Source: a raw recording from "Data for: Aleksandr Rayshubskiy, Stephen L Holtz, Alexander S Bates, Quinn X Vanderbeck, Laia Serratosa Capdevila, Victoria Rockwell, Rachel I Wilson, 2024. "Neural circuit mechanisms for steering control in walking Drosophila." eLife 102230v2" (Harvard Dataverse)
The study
The paper concerns neural circuits for steering in walking Drosophila. This collection has 177 two-photon trials of the central complex, from four experimental and four control flies. Labels suggest GCaMP6f in E-PG compass neurons, with puffs (presumably ATP) meant to activate P-EN1 neurons through the ATP-gated channel P2X2; controls lack the P-EN1 driver. All this is inferred.

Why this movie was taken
It is one trial of many, not chosen for its content, from an experimental fly inferred to be tethered on a ball. Top: green, channel 1 (inferred GCaMP6f, brighter when calcium rises); magenta, red detector, source unknown. Bottom: green dF/F of the same field, black-red-yellow-white for 0 to 1.1, relative to each pixel's 20th percentile. 250 frames, 0.2421 s each, cover 0 to 60.5 s. Pulses inferred to be puffs come at 5.4 and 39.3 s; substance, dose and site are not recorded. Each frame averages 3 volumes of 16 overlapping planes (nominal step 5 µm), so depth is lost. Smoothed, no motion correction: brain movement can alter dF/F, and dim areas may show noise. Neuropil, orientation and scale are unknown; walking is not shown.

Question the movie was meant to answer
Does the level or position of calcium signal in the labelled neurons change over the trial, and does any change relate to the puffs?

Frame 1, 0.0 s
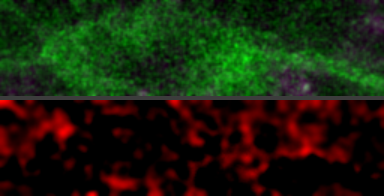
The labelled cells are probably E-PG neurons, the fly's compass cells. In other work, each E-PG neuron joins one wedge of the ring-shaped ellipsoid body to one glomerulus of the protocerebral bridge, and mutual excitation with broad inhibition confines activity to a single bump in the ring, with matching peaks in the bridge, that tracks heading. P-EN1 neurons carry turning signals from the bridge back to neighbouring wedges, pushing the bump around as the fly rotates. Flies normally lack P2X2, so a puff of ATP should depolarise only P-EN1 cells that express it; the trial asks whether driving them relocates or changes E-PG calcium.

Before the first puff, the E-PG population appears to be near its resting calcium level. GCaMP fluorescence outlines a broad arching neuropil with two brighter zones and a process-like extension on one flank, but raw brightness also reflects how densely arbors and indicator are packed, so the brighter zones need not be more active. The dF/F is low and patchy, with no compact peak that I could call a bump; much of the speckle is probably noise. A weak bump could still be hidden, because planes are collapsed and the neuropil is not identified.

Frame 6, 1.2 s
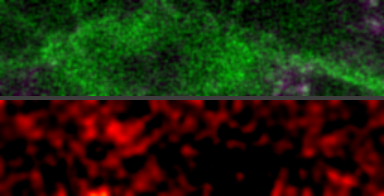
The E-PG population stays near resting calcium, with at most a weak redistribution across the arch. dF/F in the brighter zone beside the flank process rises briefly and falls back within about half a second, while the arch's opposite shoulder is slightly higher by the end. A faint bump moving between wedges or glomeruli could do this, since in other work E-PG activity moves when a fly turns, even without stimulation. However, walking is not shown, the patches are barely above the flicker, and no continuous path links them.

Brain movement is a strong alternative. The flank process gains a thin dF/F streak along its lower border as the process itself shifts downward, then the streak weakens; tissue sliding across fixed pixels would produce such an edge, whereas calcium entry should brighten the process more evenly. Because the first puff is still about four seconds away, these fluctuations set the background that any P-EN1-driven response must exceed.

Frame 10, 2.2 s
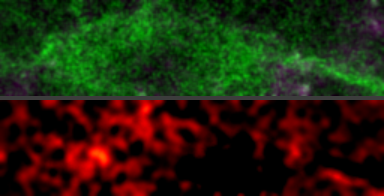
The E-PG population now seems modestly more active in the limb of the arch away from the flank process. After a dip at about 1.5 s, dF/F there recovers in two patches, one near the crown and one lower down, and both last for several frames. By 2.2 s the crown patch has faded, while the lower one is compact and GCaMP fluorescence around it is slightly brighter. This persistence makes a weak, spontaneous calcium rise more plausible than before, perhaps a faint bump, though two coexisting patches do not show one peak travelling.

Across the arch, the brighter zone beside the process stays near its dF/F floor, so its fluorescence probably reflects dense arbors or indicator more than current activity. Movement still competes: the process blurs and then sharpens, with a dF/F streak returning along it, suggesting tissue shift. No puff has occurred, so P-EN1 stimulation cannot explain this.

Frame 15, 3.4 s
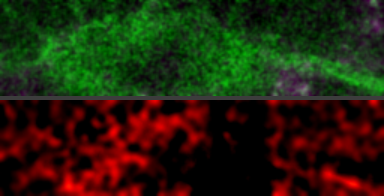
The E-PG population keeps a weak, lopsided calcium pattern: the limb away from the flank process stays modestly elevated, while the opposite brighter zone and the arch's hollow stay at the dF/F floor. The compact patch seen at 2.2 s does not last. Its peak breaks up and re-forms lower in the limb through 2.9 s, then softens into patchy signal reaching the crown by 3.4 s. These shifts are too close to the flicker to call a travelling bump, but the broad elevation has persisted.

The quiet side is informative. Noise alone should lift most pixels above their 20th percentile most of the time, so a solid dark region means fluorescence there is low for this trial. E-PG arbors there are probably less active than they will be later, perhaps through broad inhibition, although slow tissue displacement could do the same. The process's lasting dF/F streak may likewise reflect displacement. All this still precedes the first puff.

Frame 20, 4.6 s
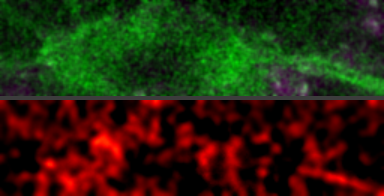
The E-PG population keeps its weak calcium elevation in the limb away from the flank process, but the elevation withdraws from the crown and settles lower. Crown dF/F fades after 3.6 s, while the limb re-forms different small peaks from frame to frame, ending with a compact patch midway down at 4.6 s. Ongoing heading-related activity could sustain this regional signal, but one frame of a sharper patch does not establish a bump.

The opposite zone leaves its floor unevenly: it brightens at 3.9 s, largely darkens at 4.1 s, then partly recovers by 4.6 s. The earlier note's reading of steady suppression there now looks too strong. So quick a fall would be demanding for GCaMP6f, which usually decays over a few hundred milliseconds, so noise or tissue movement probably contributes. The process blurs and sharpens again as its thin streak lengthens, supporting movement. All this precedes the first puff.

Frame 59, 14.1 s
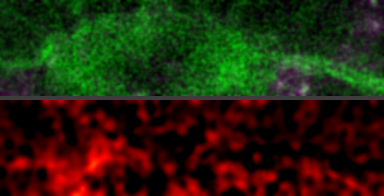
The E-PG population answers the first puff with a strong calcium rise at a new site. The zone beside the flank process is still at its floor at 5.3 s; after the puff at 5.4 s, dF/F rises at its lower end by 5.6 s and saturates there by 5.8 s. The signal then spreads up the zone, is broadest at 7.8 s, falters at 8.3 s and is gone by 9.5 s. This timing fits ATP exciting P-EN1 cells, whose activation reliably raises E-PG calcium (PMC5440168), although one puff cannot exclude coincidence. The opposite limb drops from about 0.18 to 0.06 at the same time, as if broad inhibition quieted the weaker site. The arch hardly moves and raw fluorescence rises, so displacement is an unlikely cause; the process brightens with the zone, so it may carry calcium too.

Activity then returns to the limb without visibly crossing the crown. Both sides are partly active at 8.3 to 8.5 s; the limb jumps by 9.7 s, sinks by 10.7 s, surges to the top of the scale at 11.2 s, roughly halves by 11.7 s and fades to a weak elevation by 14.1 s, while the zone stays at its floor until 12.9 s. This suggests competition between two sites, with the earlier one recovering after the imposed drive ends, though the bump could have travelled through arbors outside the field or at other depths.

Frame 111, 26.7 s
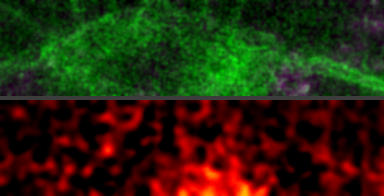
The E-PG population hands its main calcium signal from the limb to the zone beside the flank process, after a brief contest between them. The limb stays mildly elevated and surges at 17.0 to 17.3 s with the zone at its floor. At 19.9 to 20.2 s the zone flares while the limb remains partly active, but by 20.4 s the zone has collapsed and the limb is strong again. From 22.1 s the zone wins: dF/F starts at its lower end, spreads through it by 22.4 s and reaches its upper part at 23.1 s, as the limb falls to its floor by 22.8 s. It collapses by 23.8 s, lingers weakly, and regrows along the lower edge by 26.7 s, where the field may cut off its true peak.

One strong side at a time, with a failed first attempt, fits competition under mutual excitation and broad inhibition. The crown stays dim throughout, so the signal either jumped or travelled through arbors outside the field or at other depths. A turn may have prompted this, but walking is not shown. The arch barely shifts, raw fluorescence also brightens, and the process's streak rises and falls with the zone, so calcium explains these events better than displacement. Coming 17 s after the puff, the surge is hard to attribute to direct P-EN1 drive.

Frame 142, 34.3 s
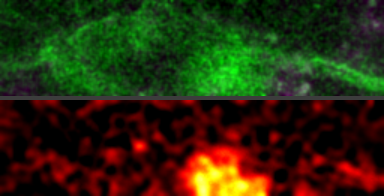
The E-PG population keeps returning to the zone beside the flank process, first as a surge that climbs through it and then as a renewed rise low down. From 27.0 s calcium builds at the zone's lower end, spreads upward to a saturating peak at 28.2 s that matches the size of the response after the puff, and fades from below, leaving a moderate signal in the upper part at 29.2 s. This resembles a bump passing across neighbouring arbors, perhaps as the fly turned, and shows that a strong climb needs no puff immediately before it.

The zone is then weak from 29.9 to 31.3 s apart from a brief rise at 30.6 s, rebuilds by 32.1 s, dips at 33.0 s, and is strong again from 33.5 s, settling at the lower end by 34.3 s. The opposite limb stays weak throughout, so no rival site takes over in view during the lull, although part of the activity may lie beyond the lower edge. Turning could set the strength too, since E-PG bump intensity rises with turning speed in other work (PMC5440168), but walking is not shown.

The arch and process shift very little and raw fluorescence brightens, supporting real calcium rises. Coming 22 to 29 s after the first puff and before the second, they are probably spontaneous: a high, variable baseline for judging the next response.

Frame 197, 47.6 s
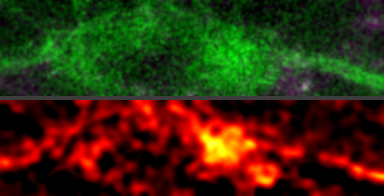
The E-PG population responds after the second puff much as it did after the first, with calcium erupting low in the zone beside the flank process and then climbing. Before the puff a moderate signal sits low in the zone, climbs into its upper part at 36.7 to 37.7 s without any new puff, and fades to a weak level by 39.1 to 39.4 s. After the puff at 39.3 s, dF/F rises at the lower end by 39.6 s and saturates there by 39.8 s. The signal then moves up, covering most of the zone at 41.5 s and reaching the crown weakly at 43.0 s. The opposite limb stays at its floor. A second rise at the same place and delay makes P-EN1 drive of E-PG neurons more likely than coincidence, and the later climb suggests that the network or a turn then moves the bump.

By 43.5 s the signal has nearly vanished, and by 44.2 s activity has re-formed low in the zone. It holds there through 45.9 s, climbs abruptly by 46.2 s, is strong in the upper part until 47.1 s, then shrinks by 47.6 s. This climb had no puff of its own, so the puffs seem to affect when and where activity starts more than whether it climbs.

From 47.4 s thin dF/F streaks follow the arch's outer border and both flank processes as the whole outline shifts, so movement explains much of that spread.

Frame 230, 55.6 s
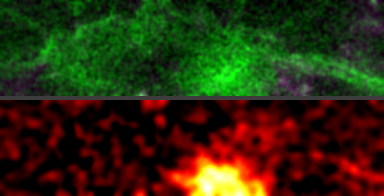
The E-PG population keeps one dominant calcium site in the zone beside the flank process, and repeatedly weakens and recharges it. The zone almost fades at 48.8 s, when a faint, diffuse signal appears for one frame over the opposite limb and crown. That frame falls while the tissue is still displaced, so it is weak evidence for a switch. The zone recovers by 50.1 s and settles into its lower part: dF/F is moderate at 51.0 s, weaker at 51.5 s, strong by 52.7 s, lower again at 54.4 s, then near the top of the scale at its lower end by 55.6 s. No sustained signal forms in the limb, as expected if mutual excitation sustains one bump while broad inhibition quiets other arbors. Changing turning or walking drive could set its strength, though some activity may lie beyond the lower edge.

Tissue movement explains these later surges poorly: the outline returns to its usual place by about 52 s, the border streaks fade with it, and GCaMP fluorescence brightens in the zone. The process's signal tends to rise and fall with the zone, which suggests that some of it is calcium in connected neurites.

At 11.7 to 16.3 s after the second puff, and resembling surges without a puff, the activity from 51 s on shows no clear P-EN1 effect.

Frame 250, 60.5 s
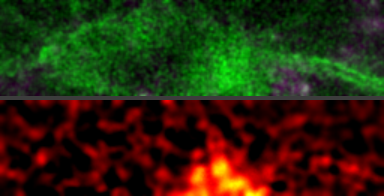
The E-PG population drives the same site, low in the zone beside the flank process, to its broadest peak of the movie, then lets it subside. Calcium spreads upward by 56.4 s, and dF/F saturates by 57.3 s as GCaMP fluorescence brightens. It drops by 58.1 s, partly rebuilds by 58.8 s, is weak at 59.8 s and re-forms lower by 60.5 s. The opposite limb stays patchy, so one bump here seems to change strength more than place, perhaps with turning or walking drive.

The flank process brightens with the zone, peaking at 57.3 s and fading by 59.8 s, as it did in earlier surges. The tissue shifts very little here, so the signal is probably calcium in neurites joined to the active arbors; in other work E-PG neurons also send processes out of the ellipsoid body to the gall and bridge (PMC5440168). Its sharpening means focus may contribute.

This peak comes 18 s after the second puff and needs no puff to explain it. Across the trial, most surges were likewise spontaneous, but the two fastest rises each began at the zone's lower end directly after a puff. That favours a P-EN1-driven response on top of a strongly fluctuating compass signal, although two puffs in one trial cannot prove it.

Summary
The labelled cells are probably E-PG compass neurons. In other work, mutual excitation and broad inhibition confine their calcium to one bump per ring, and P-EN1 input shifts it. Here activity was weak and favoured the limb away from the flank process until 5.3 s. After the puff at 5.4 s, calcium rose low in the opposite zone by 5.6 s, saturated, climbed, and was gone by 9.5 s, while the limb was quieted. The limb then surged at 10.0, 11.2 and 17.3 s. The zone flared briefly at 20.2 s, lost to the limb, and took over from 22.1 s without the crown lighting up. It then held the main signal, climbing at 27.0–28.7 s and 36.7–37.7 s. After the puff at 39.3 s a second saturating rise began low by 39.6 s and climbed until 43.0 s; another climb followed at 44–47 s without a puff. From 50 s activity fluctuated within the zone, peaking most broadly at 57.3 s. This resembles a bump that both moves and changes strength.

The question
Largely answered for this trial: calcium changed in level and position, and both puffs were followed within about 0.3 s by an abrupt rise low in the same zone, each from a weak state there. These were the two fastest rises of the trial, about twice any other at that site, and shifting the puff times at random matches them in only about 1% of cases. Tissue shifts were too small to explain them. In another experimental fly (fly 22, trial 3), all four puffs were followed within about 0.8 s by a strong signal at one site, and twice it replaced activity on the opposite side. Two trials of a control fly lacking the P-EN1 driver gave no consistent response to 14 puffs. This favours P-EN1 drive of E-PG neurons, a connection shown optogenetically (PMC5440168). However, only two puffs occurred here, one control fly was compared with different imaging geometry, and the dose and delivery are unknown. Most other surges were spontaneous: the same zone was also repeatedly active in a trial of this fly with no logged puff (trial 32), but with slower rises.

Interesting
1. Both post-puff responses began at the zone's lower end and climbed over about two to three and a half seconds. The puff may place the bump at a fixed site, from which the network or a turn carries it away; fly 22's bump also went to one site from different starting places. Moderate confidence. Test: align all trials to puffs, compare all controls, and vary the puff site.

2. Climbs at 27, 36–38 and 44–47 s ran the same way without a new puff, and at 43–44 s activity vanished high and re-formed low with no strong signal crossing to the opposite limb. The fly may have turned repeatedly in one direction, with the bump passing through arbors outside the field or too dim to see; if this were the bridge, a bump could instead leave one end of the map and reappear at the other. Low to moderate confidence. Test: identify the neuropil, track the bump in unprojected volumes, and compare it with ball rotation.

3. The flank process brightened with the zone throughout the trial, even when the signal was summed across its width (correlation about 0.9) and after allowing for small shifts, while nearby background did not. Some E-PG neurites probably carry calcium with the active arbors; focus changes may still contribute, and the thin border streaks at 47–48 s came from a real tissue shift. Moderate confidence. Test: motion-correct using a calcium-insensitive label in the same cells.

